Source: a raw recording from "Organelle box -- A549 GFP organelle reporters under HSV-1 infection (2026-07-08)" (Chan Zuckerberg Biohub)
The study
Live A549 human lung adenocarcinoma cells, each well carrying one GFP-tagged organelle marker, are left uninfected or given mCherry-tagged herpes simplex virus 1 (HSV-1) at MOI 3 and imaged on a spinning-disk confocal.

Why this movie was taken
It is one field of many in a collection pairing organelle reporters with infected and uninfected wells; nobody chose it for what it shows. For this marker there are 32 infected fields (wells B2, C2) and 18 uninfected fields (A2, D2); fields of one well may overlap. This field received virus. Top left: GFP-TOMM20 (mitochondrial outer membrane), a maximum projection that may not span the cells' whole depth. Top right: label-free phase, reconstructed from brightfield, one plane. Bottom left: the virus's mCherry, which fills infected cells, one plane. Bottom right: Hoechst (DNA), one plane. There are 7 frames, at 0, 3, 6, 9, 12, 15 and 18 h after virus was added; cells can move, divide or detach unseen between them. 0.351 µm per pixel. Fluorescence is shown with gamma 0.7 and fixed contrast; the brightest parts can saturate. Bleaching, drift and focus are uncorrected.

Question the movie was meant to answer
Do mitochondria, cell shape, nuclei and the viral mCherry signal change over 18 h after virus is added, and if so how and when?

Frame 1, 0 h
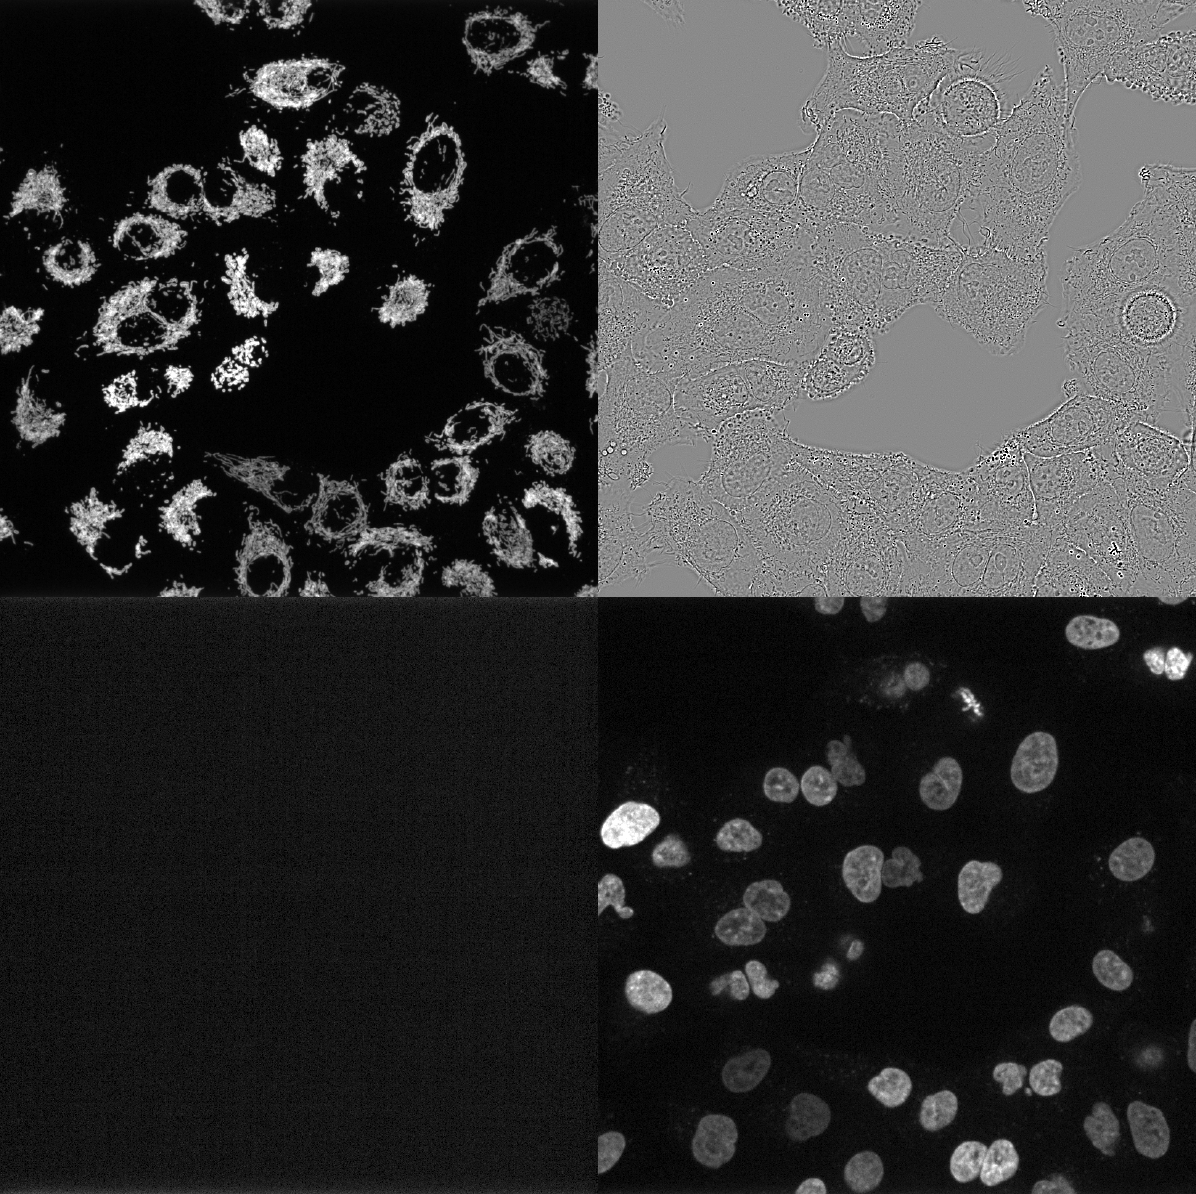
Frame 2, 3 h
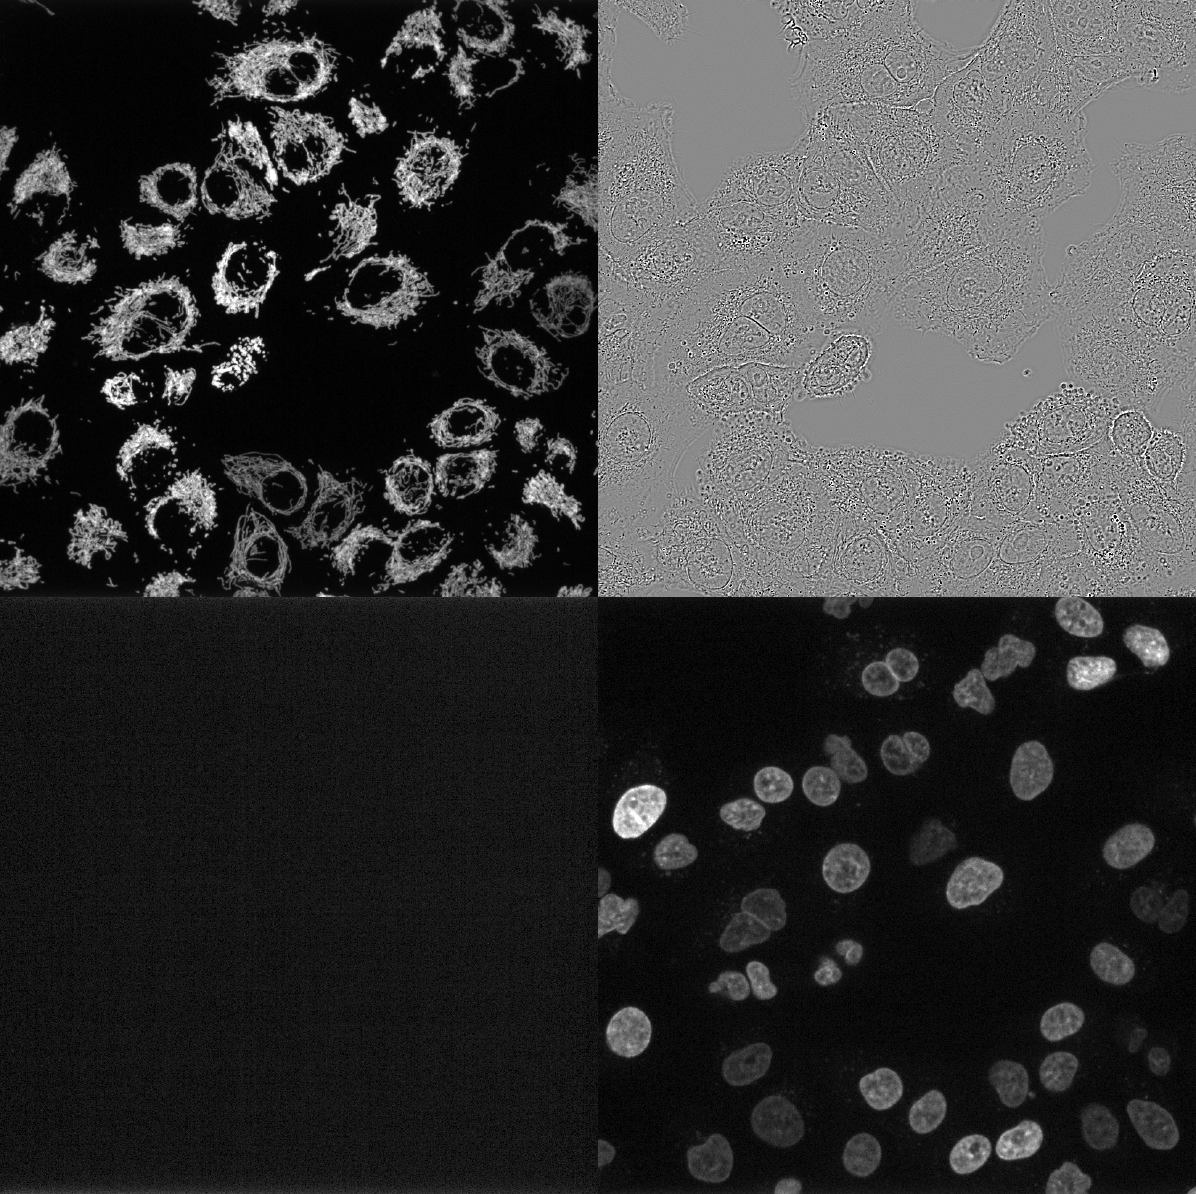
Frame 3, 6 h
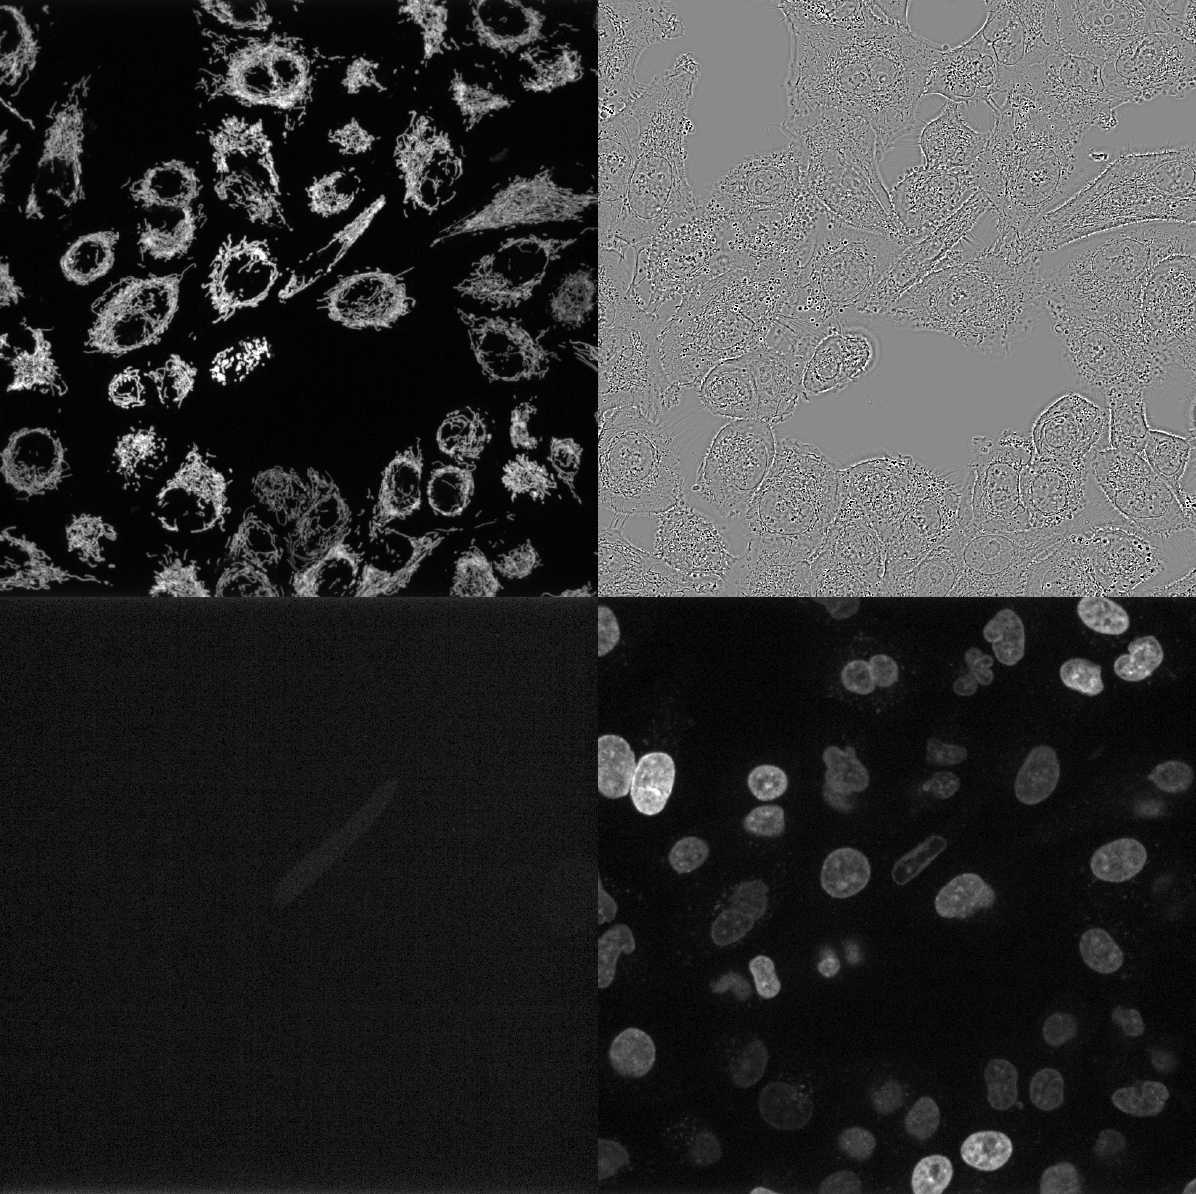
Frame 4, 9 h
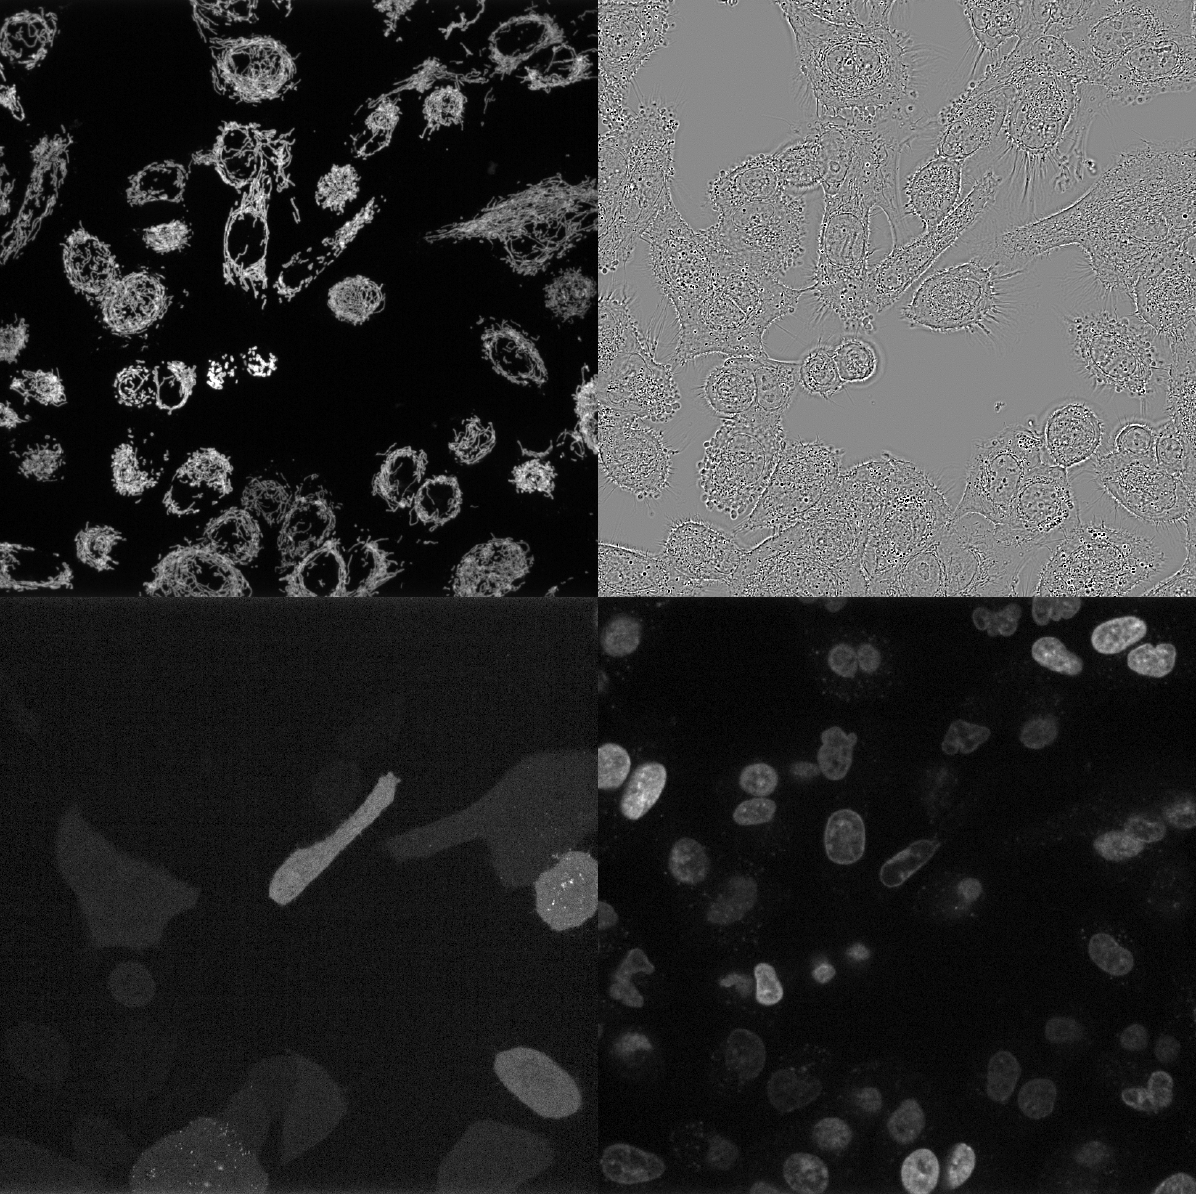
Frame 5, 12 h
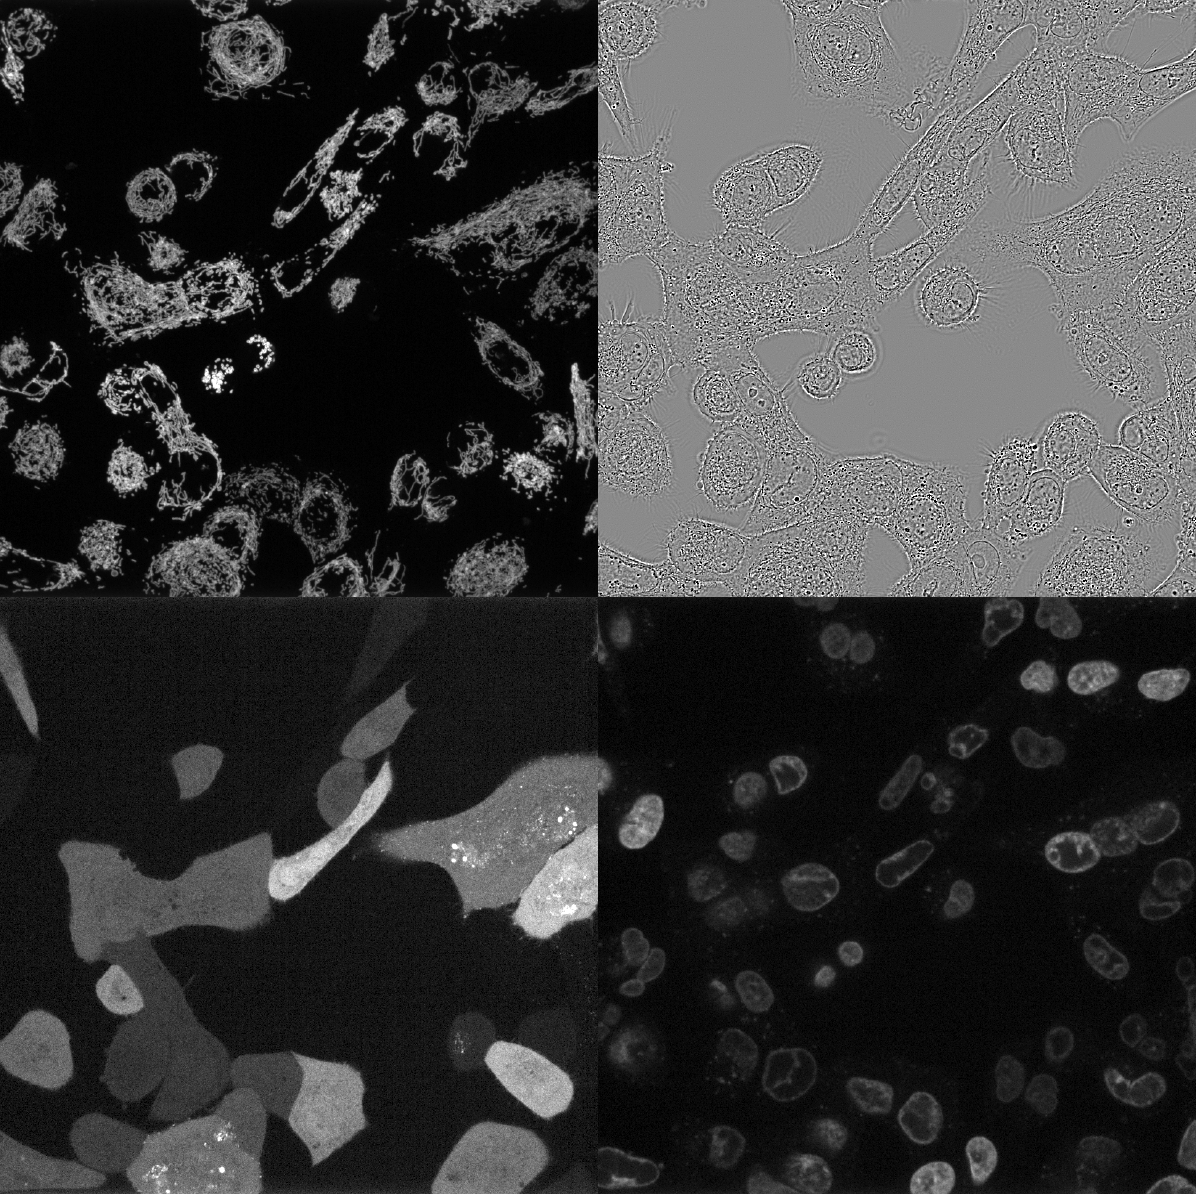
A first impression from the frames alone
Mitochondria elongate before and during reporter onset, then fragment, a two-phase response. Seen: TOMM20-labelled clumped rods become long looping tubules from 3 h, before any mCherry is visible, and are most continuous at 9 h. They then shorten to 18 h. The earlier notes measured about a fifth fewer free ends by 9 h and then a rise of nearly half; two other infected fields repeated this and three uninfected fields did not. Known: elongation and fragmentation have each been reported in HSV-1 infection in different cells. Inference: one infection may pass through both states, with the early phase driven by entry, the inoculum or innate signalling and the later one by viral gene products or stress. Contraction at 9 h could distort free-end counts by crowding mitochondria.

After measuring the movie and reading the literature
Mitochondria lengthen, then shorten, in herpes-virus wells
In three movies of cells given herpes simplex virus, mitochondria became longer before the virus's red reporter could be seen, and from 9 to 15 hours cells that had turned red had shorter ones than cells still dark; three movies without virus did not go through this sequence.

Two tests needed for cause cannot be run here: mock or UV-inactivated inoculum, and full-depth stacks. What follows is what 3 virus fields (wells B2, C2) and 3 uninfected fields show.

Mitochondria in A549 cells start alike in both groups (14.2 and 14.5 free ends per 100 px). From 3 h those in virus wells lengthen: ends fall 15-19 % to a minimum at 6-9 h in 3 of 3 fields, against -10 to +8 % in controls over 3-9 h. One control, D2_0, dips 10 % at 6 h, so that frame alone does not separate the groups. Clumped rods become looping tubules by eye, unlike controls. Dark cells in virus wells show it by three measures: free ends, a second segmentation and line continuity. At 3 h no cell counted is red.

Crowding does not explain the 3 h change, since footprint is unchanged; after adjustment 6 and 9 h are marginal. Dimming, blur, noise and sharpening do not reproduce it, and simulated projection overlap moves ends upward, the wrong way.

Later the mitochondria shorten. Red cells have 3.6 more ends than dark cells of the same field and frame over 9-15 h (2.6-4.5; 124 red, 102 dark), and shorter straight runs at each of those times. The second segmentation shows no late difference, but it also missed artificial cuts. Projection overlap could inflate late end counts. By 18 h red cells equal uninfected cells by both sensitive measures, so 'fragmentation' mainly means loss of the elongated state, with a modest excess at 12-15 h.

Whether each cell changes as it turns red is unsettled. At one threshold 23 of 31 linked cells gain ends in that step (p 0.005); at others 15 of 26, 21 of 30 and 16 of 27. Line continuity does not separate them from uninfected cells. Slow reporter onset in cells with long mitochondria therefore remains possible.

Mechanism is untested. A preprint reports HSV-1 disabling fusion, with shorter networks at 16 h (PMC13585023), which fits the late step; elongation to 12 h is the nearest published match for the early one (PMC11045090). I found no paper with both in order in one HSV-1 infection. Onset alignment across all 32 fields, with mock and inactivated inoculum, would decide it.

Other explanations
1. Inoculum, medium change or uptake without replication: open for the early phase (0.4); no mock or inactivated virus. Alone it does not explain red and dark cells differing in one field.

2. Crowding or contraction hiding ends: unlikely as whole cause (0.15). At 3 h the footprint is not smaller (3576 v 3497 px). The fit with density, area and brightness keeps 3 h (-2.0, -3.1 to -0.9) but leaves 6 h (-1.1, -2.4 to 0.0) and 9 h (-1.2, -2.4 to 0.0) marginal. The fall is greatest in sparse areas and small in some crowded ones, so fewer small separate pieces contribute.

3. Projection overlap. Overlaying a shifted copy of the same field raised ends by about 10-23 %. It cannot make the early fall in that form, but rounding or thickening cells could inflate the late rise. Against: line continuity and adjustment for area, density and shape still separate red from dark cells. Part-depth excerpting remains untested (0.2 for much of the late rise).

4. Selection: cells with long mitochondria turn red later. Open (0.25); linked-cell evidence is too threshold-dependent to exclude it.

5. Innate or bystander signalling (RIG-I/MAVS proposed in PMC7948757): untested.

6. Focus, bleaching, display scaling: dimming, noise, blur, sharpening and a 7 % size change moved ends by -2 to +5 %, not -15 %.

7. Culture drift: contributes late; controls rise 7-17 % from minimum.

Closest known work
Only passages of each were read.

PMC11045090 (opened), nearest for phase 1: HSV-1 in Vero and MEF cells; length 2.0 um uninfected, 2.8 at 8 h, 2.9 at 12 h. Same: elongation. Differs: still long at 12 h; cryo-SXT counts hinted at the reverse order (early fragmentation, later fusion), though volume argued against it and the authors noted segmentation artefacts.

PMC13585023 (opened), 2026 preprint, nearest for phase 2: HSV-1 disables fusion (MFN2 loss, OPA1 conversion from 6 h); footprint and summed branch length reduced at 16 h; UV-inactivated virus does not cause the protein changes. Differs: no early elongation or per-cell time course in passages read.

PMC9262197 (opened): timestamp virus in U2OS; longer, branched mitochondria at early and late stages; no later shortening in passages read.

PMC7948757 (opened): staged HFF cells, TOM20; separate organelles become networks with long tubules at the latest stage; proposes RIG-I-driven elongation.

PMC8609356 (opened): fragmentation in HSV-1-infected THP-1 cells; attributes conflicting hyperfusion and fragmentation reports to cell model.

PMC9366835 (opened): HCMV fragments mitochondria by 48 h.

Left as new: both states in order in one live HSV-1 infection, with red and dark neighbours differing.

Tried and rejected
My first draft claimed that each cell shortens as its own reporter appears. Re-testing narrowed it: at other mCherry thresholds 15/26, 21/30 and 16/27 cells gain ends (p 0.08, 0.02, 0.49), Sato goes the other way without significance (12 of 31 up, p 0.23), and line continuity does not beat uninfected cells (p 0.18).

Sato: early fall yes, late rise no; blind to synthetic cuts. Cuts of 3 per 100 px moved the main metric only 13.8 to 15.1-15.3 and line continuity 0.754 to 0.741, so both are weakly sensitive.

Paired linked cells: 0-3 h not significant (p 0.11), 0-6 h p 0.012 (n 24, 15); clock-time late changes not significant. Early 3 h steps, infected v uninfected, p 0.042. Length-weighted object size rose early in infected fields but also in D2_0 at 6 h (64 to 108). Mean length of unbranched objects was noisy. Red v dark: one field-frame reverses at the highest threshold. Literature searches found no biphasic HSV-1 report; the tool covers openly licensed papers only. One script failed on formatting, rerun.

